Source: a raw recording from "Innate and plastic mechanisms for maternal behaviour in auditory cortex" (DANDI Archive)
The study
Virgin female mice can learn to retrieve isolated pups while co-housed with a mother and litter. The authors imaged calcium in excitatory or inhibitory auditory cortex neurons while playing tones, pup distress calls and calls with altered timing, and asked how much sensitivity to calls is innate and how experience and oxytocin shape it.

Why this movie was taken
It is one of many raw recordings, made to compare responses across stages of co-housing; nobody chose it for what it shows, so it may be uneventful. Mouse NV33 (C57BL/6) was tested for retrieval every 12 hours and had just begun to retrieve. Prototypical pup calls (those with the most common interval between syllables) were played, but sound times are not stored. In vivo two-photon imaging, one grey panel: a calcium indicator (type not recorded) in inhibitory neurons, brighter as calcium rises with firing. The clip is 230 frames, about 0.26 s apart, 0 to 58.62 s, from a 1220-frame recording. A 5-frame (1.3 s) running mean and slight smoothing blur brief events; flickering grain is photon noise. Contrast is fixed; motion and bleaching are uncorrected. Scale and depth are unknown; the picture may be rotated or mirrored.

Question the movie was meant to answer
Do inhibitory neurons change in brightness while prototypical calls are played at this stage, and if so which cells and when?

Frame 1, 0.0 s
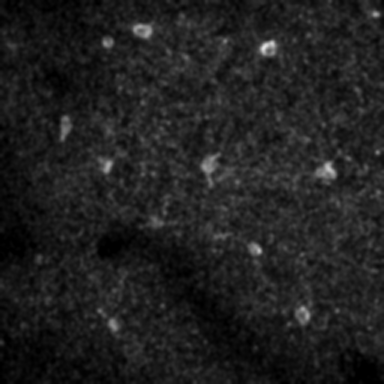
Inhibitory interneurons of the auditory cortex are being filmed in a virgin female that has just begun to retrieve pups. These GABA-releasing cells are a minority among excitatory neurons that carry no indicator here, so only about ten cell bodies stand out, widely spaced in dim, grainy neuropil that probably includes their fine dendrites and axons. When an interneuron fires, calcium enters through voltage-gated channels and its indicator brightens, then fades over roughly a second as calcium is pumped out. In auditory cortex generally, such cells are driven by thalamic and local excitatory input and shape the timing and selectivity of their neighbours' responses. The experiment asks whether prototypical calls recruit them at this stage.

For now the frame gives only a starting level. Several somata form rings around a darker centre, as expected when indicator stays in the cytoplasm and out of the nucleus, which suggests healthy, unsaturated cells. A central neuron extends two short processes, probably proximal dendrites. The dark patch and diagonal band are probably blood vessels or their shadows. Brighter cells need not be firing more, since expression and focal depth also set brightness; only change over time will show activity.

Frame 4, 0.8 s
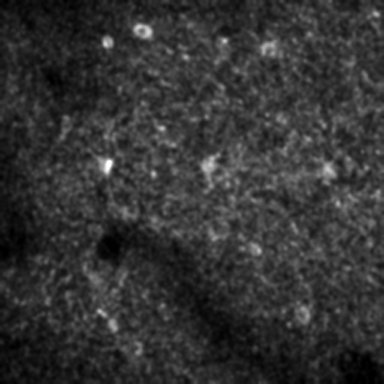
The inhibitory neuropil gains signal across the whole field, nearly doubling in brightness within 0.8 s, probably because calcium enters many fine dendrites and axons while the tissue also moves slightly. The fine pattern of processes present at the start largely persists and gains contrast as it brightens, which favours calcium over replacement by a new slice. One interneuron left of the central cell brightens steadily to become the brightest in the field. The central cell, the upper-left ring cell and the small round soma beside it brighten too, by more than the surrounding neuropil seems to add.

Not every cell follows. The upper-right ring-shaped soma and the elongated cell dim, and the rightmost soma gains little and loses contrast against its brighter surroundings. A small depth shift, for example as the animal moves, would explain these opposite changes; inhibition of the upper-right cell is also possible. Movement and calcium are therefore probably mixed here, and without sound times neither can be tied to a call. The running mean would also spread an abrupt change into this gradual ramp.

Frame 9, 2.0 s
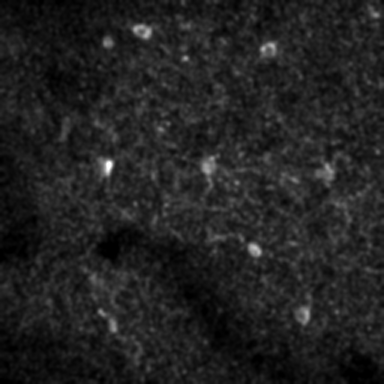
The calcium signal in the inhibitory neuropil probably peaks and clears, while some cells remain displaced from their starting focus. The neuropil is brightest at about 1.0 s and loses nearly half its signal by 2.0 s, a time course expected when calcium is pumped out of fine processes. The upper-left ring cell, the small round soma beside it and the central cell fade with it.

The upper-right and rightmost somata do not recover yet. The upper-right cell is dimmest at about 1.5–1.8 s, when the neuropil is already fading, and the rightmost cell continues to lose signal until then. Their outlines look clearer mainly because the background has darkened. This lag suggests that tissue position settles more slowly than the neuropil signal, although inhibition of these two cells is possible. The oval soma beyond the vessel brightens modestly, with a thin process, probably a dendrite, beside it.

The left neuron peaks at about 1.3 s and stays the brightest while its surroundings fade. A real calcium rise that decays more slowly than the neuropil is plausible, though incomplete return to the starting plane could also keep it bright.

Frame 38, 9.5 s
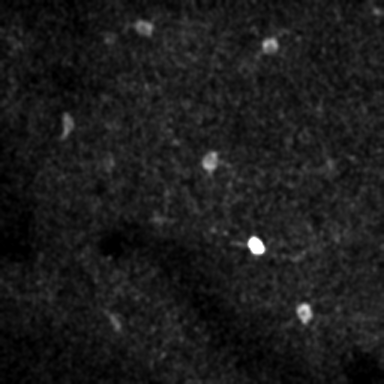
Two interneurons now probably fire strongly, one after the other. The upper-right soma brightens by 3.3 s and stays at the display limit until about 7.7 s; its nearest labelled neighbours do not rise with it, which favours calcium entry over movement. Because it stays high for several seconds, repeated or sustained spiking is more likely than one brief burst. The oval soma beyond the vessel makes a small rise at about 4.4–5.6 s, then surges by 8.2 s beyond the display range, with a thin process, probably a dendrite, beside it. Its ring-shaped neighbour joins the small rise and climbs again from about 8 s, so the pair may share input.

The left neuron fades over about 3–5 s, consistent with a calcium rise decaying. From about 8 s the tissue also slides sideways, by about a quarter of the oval soma's width by 9.5 s. The upper-right cell falls exactly as this happens, so its loss is probably mostly focus. The rightmost soma nearly vanishes, the central soma rounds and the crescent-shaped one sharpens. Unlike near 1 s, the neuropil hardly brightens, so this is a different kind of movement. It could exaggerate the oval cell's surge. Without sound times, none of these events can be tied to a call.

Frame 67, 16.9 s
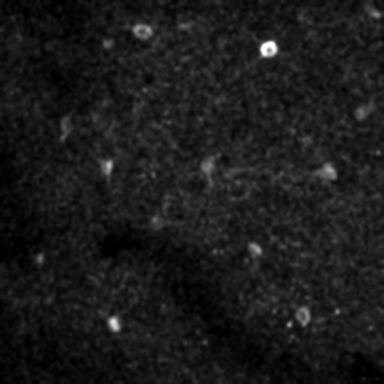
The oval interneuron and the ring-shaped soma nearest it, farther from the vessel, probably undergo overlapping calcium rises. The oval cell stays beyond the display range through 12.8 s and nears baseline by 13.8 s, as expected when spiking stops and calcium is cleared. Its neighbour climbs gradually, reaches the display limit between 10.8 and 12.3 s and fades over the same second. Shared excitatory drive could link their decline, but the tissue is also moving: the sideways shift is largest near 10 s and mostly reversed by 12.3 s, as the rightmost soma returns and the central cell's processes reappear. Both cells remain intense after most of that reversal, so depth alone is unlikely to explain their surges.

The upper-right neuron brightens again between 11 and 12 s, just as the shift reverses, and stays at the display limit. Its low level near 9.5 s was therefore probably lost focus rather than an end to firing. The elongated cell across the vessel brightens from about 12.5 s and the left neuron gradually from about 13.5 s, by activity, residual drift or both.

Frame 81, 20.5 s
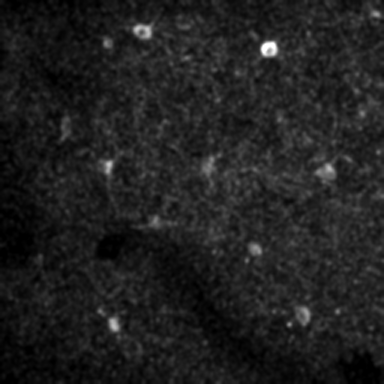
The upper-right interneuron probably holds its calcium high throughout, while slow tissue drift explains most early changes and a broad rise begins at the end. Its soma stays beyond the display range with a dark nucleus, which supports sustained or repeated spiking, although clipping could hide smaller changes and strong indicator expression could contribute.

The rightmost soma softens slightly by 18.2–20.0 s, the neuron beside the vessel gains two thin lateral processes, probably dendrites, and a descending process sharpens below the left neuron. Small opposite changes like these fit a slightly different depth slice. The elongated cell across the vessel dims gradually until about 19–20 s, from calcium clearance, drift or both.

Between 20.0 and 20.5 s the neuropil brightens broadly by about a third. The upper-left ring cell, the left and central neurons, the rightmost soma, the neuron beside the vessel and the elongated cell across it all brighten in the same half second. Part of each gain is the surrounding neuropil, but so many cells rising together suggests a shared calcium rise, a shared focus change or both. The oval cell and its ring-shaped neighbour do not join.

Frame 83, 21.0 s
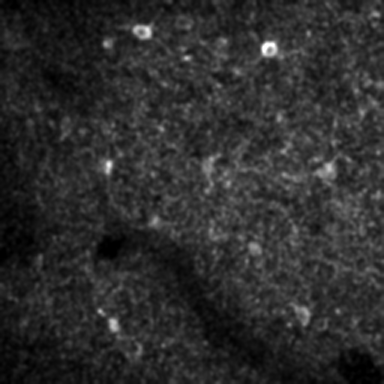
The field's fine inhibitory dendrites and axons brighten strongly and together, most likely because calcium enters many of them at once, while the tissue also moves a little. The neuropil is now about twice as bright as at 20.0 s. The fine pattern of processes seen during the preceding seconds is largely retained and gains contrast in proportion to the overall rise. A new slice would replace that pattern, and a mere change in illumination would brighten every soma alike, which does not happen.

Several cell bodies rise too. The upper-left ring cell, the small round soma beside it and the left neuron gain more than their surroundings do, and the upper-left cell keeps its shape, so a real somatic response is plausible. The oval cell and its ring-shaped neighbour barely change, and the elongated upper-left-side cell loses contrast. The upper-right neuron begins to dim, through focus, calcium clearance or inhibition.

The flare resembles the one near 1 s in speed and pattern, so the two probably share a cause. A call, movement or a change in arousal could each recruit inhibitory processes broadly. In awake mice, sounds can evoke brief body twitches (PMC13326863), so a call and movement could also act together.

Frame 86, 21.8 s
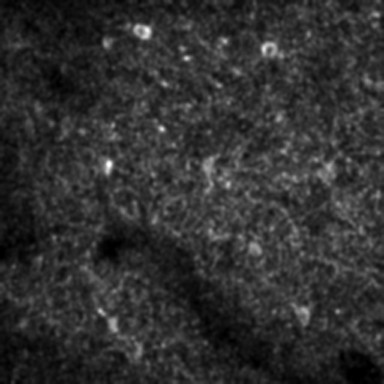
The neuropil's calcium rise probably reaches its peak while the upper-right interneuron loses much of its signal, probably because tissue movement is carrying it out of focus. The neuropil is brightest at about 21.5 s and has begun to fade by 21.8 s. Over the same 0.8 s the upper-right cell's rim falls steadily from clipping, and the lower side fades most, leaving an open ring with a larger dark nucleus. Calcium clearance or inhibition alone should dim the cytoplasm fairly evenly, so this lopsided loss favours a new slice through the cell, although uneven rim thickness and earlier clipping complicate the comparison.

Other cells support some shift: the rightmost soma and the neuron beside the vessel fade into neuropil and the elongated cell across the vessel thins. The central neuron and its descending process become clearer, and the left neuron and upper-left ring cell reach their highest levels of this event. The same fine processes and puncta that brightened near 1 s are bright again, which strengthens the resemblance between the two flares.

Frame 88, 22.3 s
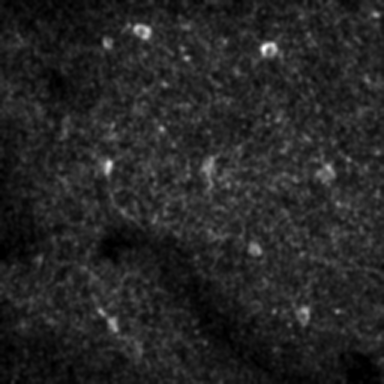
The calcium signal in the inhibitory processes is probably clearing, as the tissue settles back toward its earlier focus. Between 21.8 and 22.3 s the neuropil loses about a third of its signal, and its fine fibres and puncta fade across the field. The rise took about a second and the fall is similarly quick, as expected for a brief calcium event blurred by the running mean.

The upper-right interneuron's rim brightens again and its lower side fills in. Its loss by 21.8 s was therefore mostly focus, with calcium probably still high, though renewed spiking is possible. The rightmost soma and the small compact soma between it and the vessel band stand out better, but mainly because their surroundings darken; neither gains signal. A triangular soma farther along the vessel takes on a ring-like outline. The left neuron and upper-left ring cell dim more slowly than the neuropil, which fits either slower clearance from cell bodies or a plane that still favours them. No soma shows a new rise.

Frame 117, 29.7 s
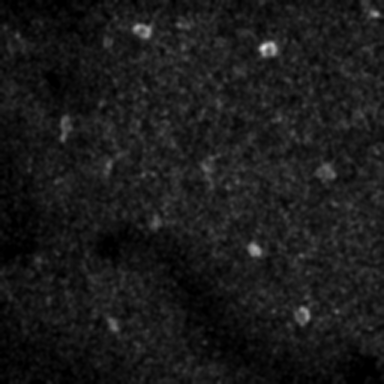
The compact oval interneuron beyond the vessel, apparently the cell that surged at 8–12 s, probably fires a brief burst. It starts to rise at 24.8 s, reaches the display limit at about 25.6–26.4 s, loses most of that gain by 27.1 s and nears its starting level by 29.7 s. The earlier rise lasted several seconds, so spiking was probably shorter this time. Its ring-shaped neighbour makes a smaller rise at the same time, by roughly a quarter, peaking near 25.9 s and gone by 27 s, which leaves some shared drive possible.

A slight tissue shift accompanies the burst: the upper-right and rightmost somata dip near 26 s and recover, as they did during the sideways slide near 10 s, though the shift is much smaller. The left neuron also fades then and stays low. The oval cell holds its position and more than doubles its signal, so calcium entry remains the better explanation, with movement or arousal as a possible partner. Without sound times, the burst cannot be assigned to a call.

The neuropil stays dim after falling by 23.6 s. Slow drift probably continues: the central neuron fades as the elongated cell on the left reappears. The upper-right neuron stays bright overall but is less intense than at 13–20 s.

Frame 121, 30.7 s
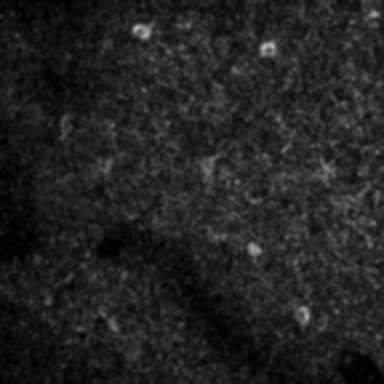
The inhibitory neuropil begins a third broad brightening, like those near 1 and 21 s, probably again a calcium rise in fine processes accompanied by a small depth shift. It starts at about 30.5 s and the neuropil is nearly half again as bright by 30.7 s.

The rightmost interneuron best shows the movement. Its rounded soma changes little until 30.2 s, then by 30.7 s gives way to a small star with several thin arms. A cell cannot remodel that fast, so the imaging plane has probably slid to the edge of its soma, where proximal dendrites leave in several directions; calcium entering those dendrites would help them show. A multipolar cell, a shape shared by several interneuron classes, is possible. The small soma beside the vessel and the elongated cell lose contrast, and the upper-right neuron dims.

The oval cell does not change, while the upper-left ring cell and the left and central neurons begin a slight rise. Flares near 1, 21 and now 31 s suggest a repeated trigger, possibly a call or a movement it provokes, but the missing sound times leave that open.

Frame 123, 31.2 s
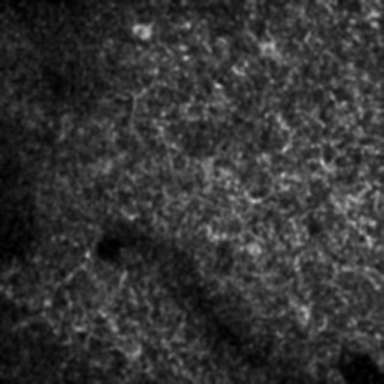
The inhibitory dendrites and axons brighten further, by about 60% between 30.7 and 31.2 s, so calcium is probably entering many of them together while the plane also shifts more than in the two earlier flares. Much of the fine pattern from quieter periods is still recognisable and simply stronger, and it matches the pattern of the flares near 1 and 21 s, which argues against a wholly new layer. The extra structure here is real too: branched fibres, probably dendrites, appear near the upper-left ring cell and beside the vessel.

Movement best explains the cell bodies that are lost. The upper-right ring collapses to a diffuse patch and its ring-shaped counterpart near the oval cell narrows into a wedge with a process, changes of shape that calcium alone would not produce. The oval cell keeps its brightness but is partly hidden by the brighter neuropil. The upper-left cell keeps its shape and brightens slightly.

The rightmost cell's star-shaped profile becomes a curved strand edging a dark round gap, possibly an unlabelled cell, which weakens the inference that it is multipolar. Somatic and neuropil signals need not match, because processes in this slice come from many cells whose bodies lie elsewhere.

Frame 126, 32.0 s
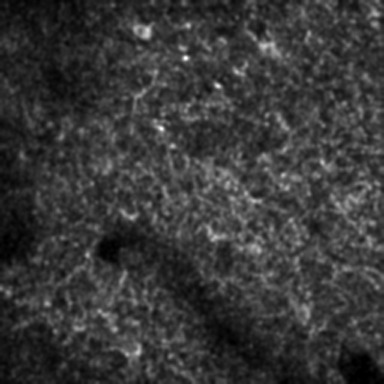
The third flare of inhibitory dendrites and axons reaches its peak and begins to fade, probably as calcium starts to clear from these processes while the plane is still shifted. The neuropil is brightest at about 31.5–31.7 s, the strongest level so far, then dims modestly by 32.0 s, most clearly on the upper-right neuron's side of the vessel. The curved strand, the arc around a dark gap and the branched fibre near the upper-left ring cell keep their shapes, and the lost somata have not returned. Fading without reversal of structure supports a calcium component, possibly driven by sound, arousal or movement.

Some depth drift continues: several puncta, perhaps boutons or cut dendrites, stand out more as the neuropil fades, and the upper-right neuron's diffuse patch tightens into a wedge with a process. The running mean delays both trends, so their order is uncertain. The upper-left ring cell, which keeps its outline, brightens slightly further. It did the same in the flares near 1 and 21 s, so it may be responding along with the neuropil, although added neuropil light accounts for part of this gain.

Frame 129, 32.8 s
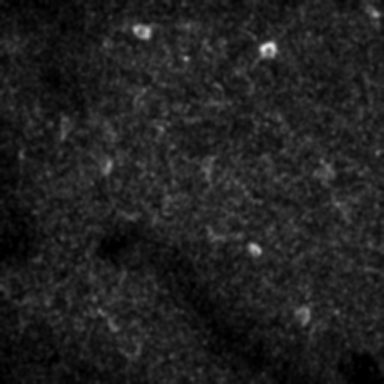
The third flare ends: calcium probably clears from the inhibitory dendrites and axons as the tissue slides back toward its earlier focus. The neuropil loses about half its signal between 32.0 and 32.8 s, and the puncta and branched fibre fade with it. From 32.3 s the upper-right cell closes from a wedge into a bright ring around a dark nucleus, a change of shape that shows refocusing, so its calcium probably stayed high throughout.

The oval cell, the left neuron and the elongated cell stand out again mainly because the background darkens; their own signal hardly changes, and the oval cell shows no burst. Its ring-shaped neighbour and the rightmost soma are still faint, so the return is incomplete.

Clearance and refocusing run together here and cannot be ordered under the running mean. The three flares peak near 1.0, 21.5 and 31.7 s, separated by two intervals and one interval of about 10.2 s. That regularity suggests a repeated trigger such as playback. The sideways slide near 10 s differs, since it began at about 8 s and brought little neuropil signal, although a very small neuropil rise near 11.3 s falls on the same schedule.

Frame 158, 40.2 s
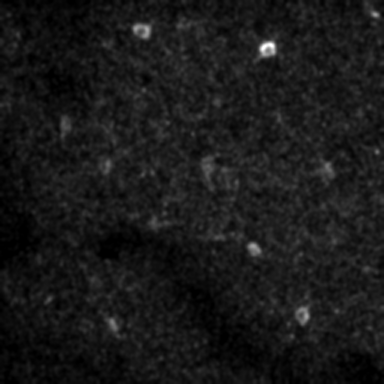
The compact oval interneuron beyond the vessel probably fires another brief burst. Its soma dims slightly by 35.3 s, brightens sharply to a peak near 36.3 s, loses most of that gain by 37.6 s and is back near its starting level by 38.7 s. It keeps its place and shape, and its ring-shaped neighbour does not rise with it, so calcium entry and clearance in this one cell fit better than movement or a shared drive. The time course resembles its burst near 26 s, though weaker. Without sound times, it may reflect a call or spontaneous firing.

Just before it, at about 34–35 s, the left neuron, the rightmost soma, the elongated cell across the vessel and the neuron beside it brighten together, then fade by 36 s. The neuropil had already settled by 33.3 s and rises only slightly here. The rightmost soma regains an angular outline and the left neuron's descending process sharpens, so a small separate shift in focus probably explains most of this shared rise, though a common calcium input cannot be excluded. The left and rightmost cells then decline further by 40.2 s.

The upper-right neuron stays bright throughout, consistent with persistently high calcium, though strong indicator expression could contribute.

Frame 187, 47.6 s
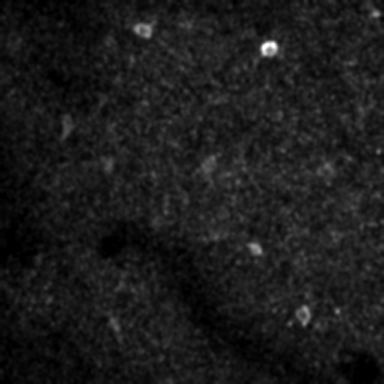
The compact oval interneuron beyond the vessel probably fires repeatedly for several seconds, a longer event than its bursts near 26 and 36 s. Its soma reaches the display limit by about 41.7 s, stays near it through 45.1 s and is close to its starting level by 46.3–46.8 s, so calcium clears within about a second once spiking stops.

The tissue slides sideways during this event, by about a third of the oval soma's width, as it did during the surge at 8–12 s. A ring-shaped soma absent before appears by 42.7 s, blurs by 44.0 s and is almost gone by 45.1 s, while the rightmost soma fades and the central cell sharpens with its descending process. The upper-right neuron dims from about 41 s, is lowest near 43 s and recovers partly by 44.5 s while the oval cell stays intense. The oval cell is back at baseline by about 46.5 s although the slide has not fully reversed, so focus alone cannot explain the surge.

The oval cell's ring-shaped neighbour peaks near 42.2 s and falls by 43.3 s, with a second smaller rise near 44.8 s; it also looks larger and rounder at first, so shared drive remains uncertain. The neuropil rises only slightly near 42 s, far less than at 21 or 31 s. Movement or arousal could contribute to the oval cell's firing, as could calls.

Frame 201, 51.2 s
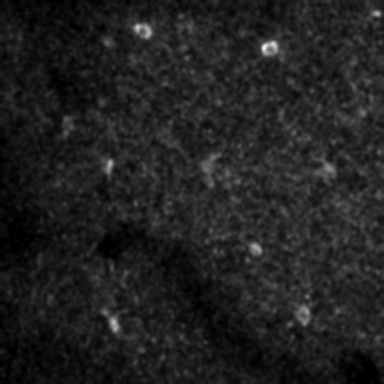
The imaged tissue probably drifts slowly through depth, while two interneurons may add a modest calcium rise. The left neuron brightens from about 48.9 s and stays up through 51.2 s. The elongated cell across the vessel also gains signal, most clearly by 50.7–51.2 s. The pair brightened together after 13 s too, so they may share an input or simply come into focus together. The left neuron's curved descending process, probably a dendrite, is clearest at 48.9–50.7 s and then fades while its soma stays bright.

Structure favours drift. The rightmost soma returns by 48.1 s and turns from a lobed to an angular shape, with a beaded fibre, perhaps its dendrite, leading toward it by 50.7 s. Other short fibres come and go at 48.9–49.9 s. The upper-right neuron's rim loses clipping by 51.2 s as its nucleus clears, through focus, calcium clearance or both. The compact oval cell does not burst, and no common recruitment of the cells stands out.

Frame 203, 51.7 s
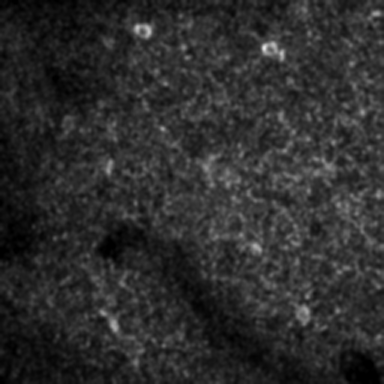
The inhibitory dendrites and axons brighten together again, probably a fourth calcium rise accompanied by a small depth shift. The neuropil begins to rise at 51.2 s and gains about half its brightness by 51.7 s, most on the upper-right neuron's side of the vessel. As in the earlier flares, the fine pattern from quieter periods is largely kept and becomes stronger.

Movement shows in cell shape. Over the same half second the rightmost soma breaks up into a faint branching profile and the oval cell's ring-shaped neighbour loses its dark centre, while a short process appears beside the upper-right neuron as it dims. Thin fibres emerge below the rightmost cell, near a small dark gap that may be an unlabelled cell. The oval cell does not lose signal; it only stands out less. The upper-left cell keeps its ring and brightens slightly.

This flare starts about 20 s after the weak neuropil rise's predecessor near 31 s, and so fits the roughly 10.2 s spacing of the earlier ones, with the very small rises near 11 and 42 s filling the gaps. That strengthens the case for a repeated trigger, perhaps playback, acting on the neuropil directly, through evoked movement, or both; missing sound times leave this unproven.

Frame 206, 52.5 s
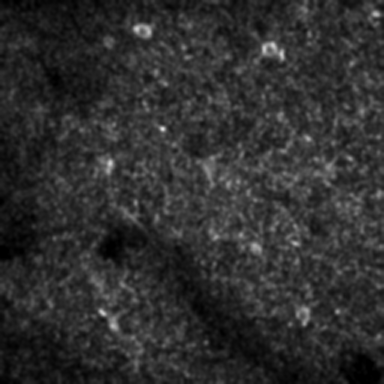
The calcium rise in the inhibitory processes probably passes its peak while the imaged plane is still slightly shifted. The neuropil stays bright through 52.0–52.2 s and dims modestly by 52.5 s, most clearly on the upper-right neuron's side of the vessel, a peak about a second after onset as in the earlier flares. A thin straight fibre, probably a dendrite or axon, also sharpens along the vessel's edge from 52.0 s.

The upper-right neuron is dimmest at about 52.0 s and its ring opens on the lower side, while a narrow profile above the vessel's rounded end broadens into a soma-like patch. Such lopsided changes in shape favour new slices through cells over firing.

The left neuron brightens by about a quarter in displayed intensity, continuing as the neuropil passes its peak, and the small round soma beside the upper-left ring cell becomes clearer, as it did near 1 s. Both could be responding more slowly than the neuropil or coming into focus; neither is convincing alone. The upper-left cell stays slightly brighter than before the flare.

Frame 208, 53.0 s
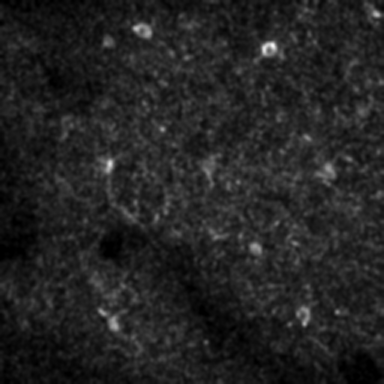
The fourth flare ends as calcium probably clears from the inhibitory dendrites and axons and the tissue returns toward its earlier focus. The neuropil dims progressively from 52.5 to 53.0 s, losing about a third of its signal, while the rightmost soma grows from a small knot on a fibre into an angular body, a change of shape that needs refocusing. The upper-right neuron closes its open ring and brightens, so its calcium probably stayed high throughout.

The compact soma between the rightmost cell and the vessel looks rounder and clearer against the darker background but gains no signal. The left neuron reaches its highest level of this event as its curved descending process, probably a dendrite, becomes clear. It peaks about 0.8 s after the neuropil, so it may hold a slower calcium rise, or the returning plane may simply pass through its centre. The small round soma beside the upper-left ring cell stays clear, whereas it had faded by 2.0 s after the first flare, so the return is incomplete or follows a different depth.

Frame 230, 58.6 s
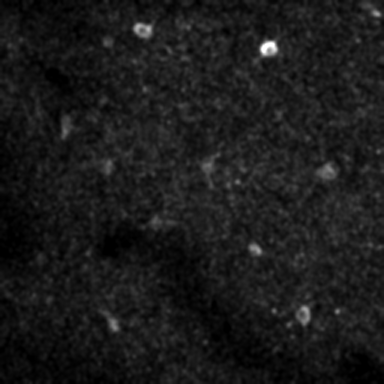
The compact oval interneuron near the vessel, apparently the same cell as the compact soma at 53.0 s, probably fires another brief burst. Its soma changes little until 54.0 s, brightens sharply by 54.5–54.8 s, peaks near 55.3 s and is close to its starting level by 56.8 s. It keeps its place. Its ring-shaped neighbour makes a smaller, later rise near 56 s, and the elongated upper-left-side cell brightens clearly at about 56–57 s before fading again, possibly its own calcium rise or a brief gain in focus. Slight dips of the upper-right and rightmost somata near 55.3 s show that a small shift accompanies the burst, too small to explain the oval cell's gain.

Like the bursts near 26 and 36 s, and the small rise near 5 s, this one follows a neuropil flare by about 3–5 s. Arousal, a call or their shared timing could contribute, but chance remains possible.

The neuropil is back to its resting level by about 54 s, and the left neuron's curved process disappears as its soma fades. The upper-right neuron stays bright. Over this clip, the oval cell gives the clearest activity in a single soma and the neuropil the clearest shared signal; neither can be assigned to calls without sound times.

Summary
Inhibitory interneurons of auditory cortex turn spiking into calcium entry, which brightens their indicator until calcium is cleared. Their GABA release generally shapes the timing and selectivity of neighbouring responses, but this movie does not show that output.

Two signals stand out. The inhibitory neuropil roughly doubles in brightness near 1.0, 21.5, 31.7 and 52.2 s, rising in about a second and fading in one or two. The same fine pattern of processes is largely kept and gains contrast in proportion, so calcium entry into many dendrites and axons is the likely main cause. The upper-left ring cell keeps its shape and rises slightly with each flare. Small depth shifts accompany the flares and explain why the upper-right ring opens and the rightmost soma changes shape.

The compact oval interneuron gives the clearest activity in one cell: several-second rises at about 8–13 s and 41.5–45 s, brief bursts near 26, 36 and 55 s, and a small rise near 5 s. Its ring-shaped neighbour often rises less and at slightly different times. The upper-right interneuron is bright from 3.3 s whenever in focus, most intensely before about 25 s.

Sideways slides of the tissue at 8–12 and 41–45 s are a different movement, with little neuropil signal, and slow drift continues between events.

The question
The movie answers this partly. Inhibitory neurons do change brightness. As a population, their processes brighten together four times, with very small rises near 11.3 and 42.2 s; among cell bodies, only the upper-left cell follows all four flares, modestly. The oval cell's bursts at 25–27, 36–38 and 54–57 s are the best single-cell evidence: slight shifts accompany two of them, but similar shifts at other times leave the cell unchanged. Its longer events overlap the slides. Changes in the left, elongated and rightmost cells cannot be separated from focus. Whether any change is evoked by prototypical calls is not answered, because sound times are missing. One session cannot show an effect of co-housing or retrieval learning.

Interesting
1. The neuropil flares keep a fixed clock. All four peak at the same frame of a 40-frame (10.2 s) cycle, and the two weak rises fall close to the same schedule. Another recording of this mouse, after 5 days of co-housing, flares at the same point of that cycle to within a frame, and one from another mouse (NV47) shows a weaker version; two other recordings, including one of this mouse at this stage, do not. A free-running rhythm is therefore unlikely and a trial-locked trigger such as playback is likely, though an effect of the acquisition clock is not excluded. Sounds can evoke whisking with whole-body twitches in mice (PMC13326863), so a call response and movement may be mixed. Sound times, body or face video and a calcium-insensitive reference label would separate them.

2. The oval cell's brief bursts, and its small rise near 5 s, follow the four flares by about 3–5 s, while its two longer events overlap the sideways slides. This could mean delayed arousal, a call response or chance; confidence is low with so few events. Aligning bursts to motion and sound over all 1220 frames, against shuffled times, would test it.

3. The upper-right cell stays bright around a dark nucleus while the oval cell fires intermittently. These may be different interneuron classes or inputs, with tonic firing in the former, or the former may simply express more indicator. Confidence in the difference is moderate, in its cause low. Unclipped, motion-corrected traces, targeted electrical recording and later staining for parvalbumin, somatostatin or VIP would distinguish these.

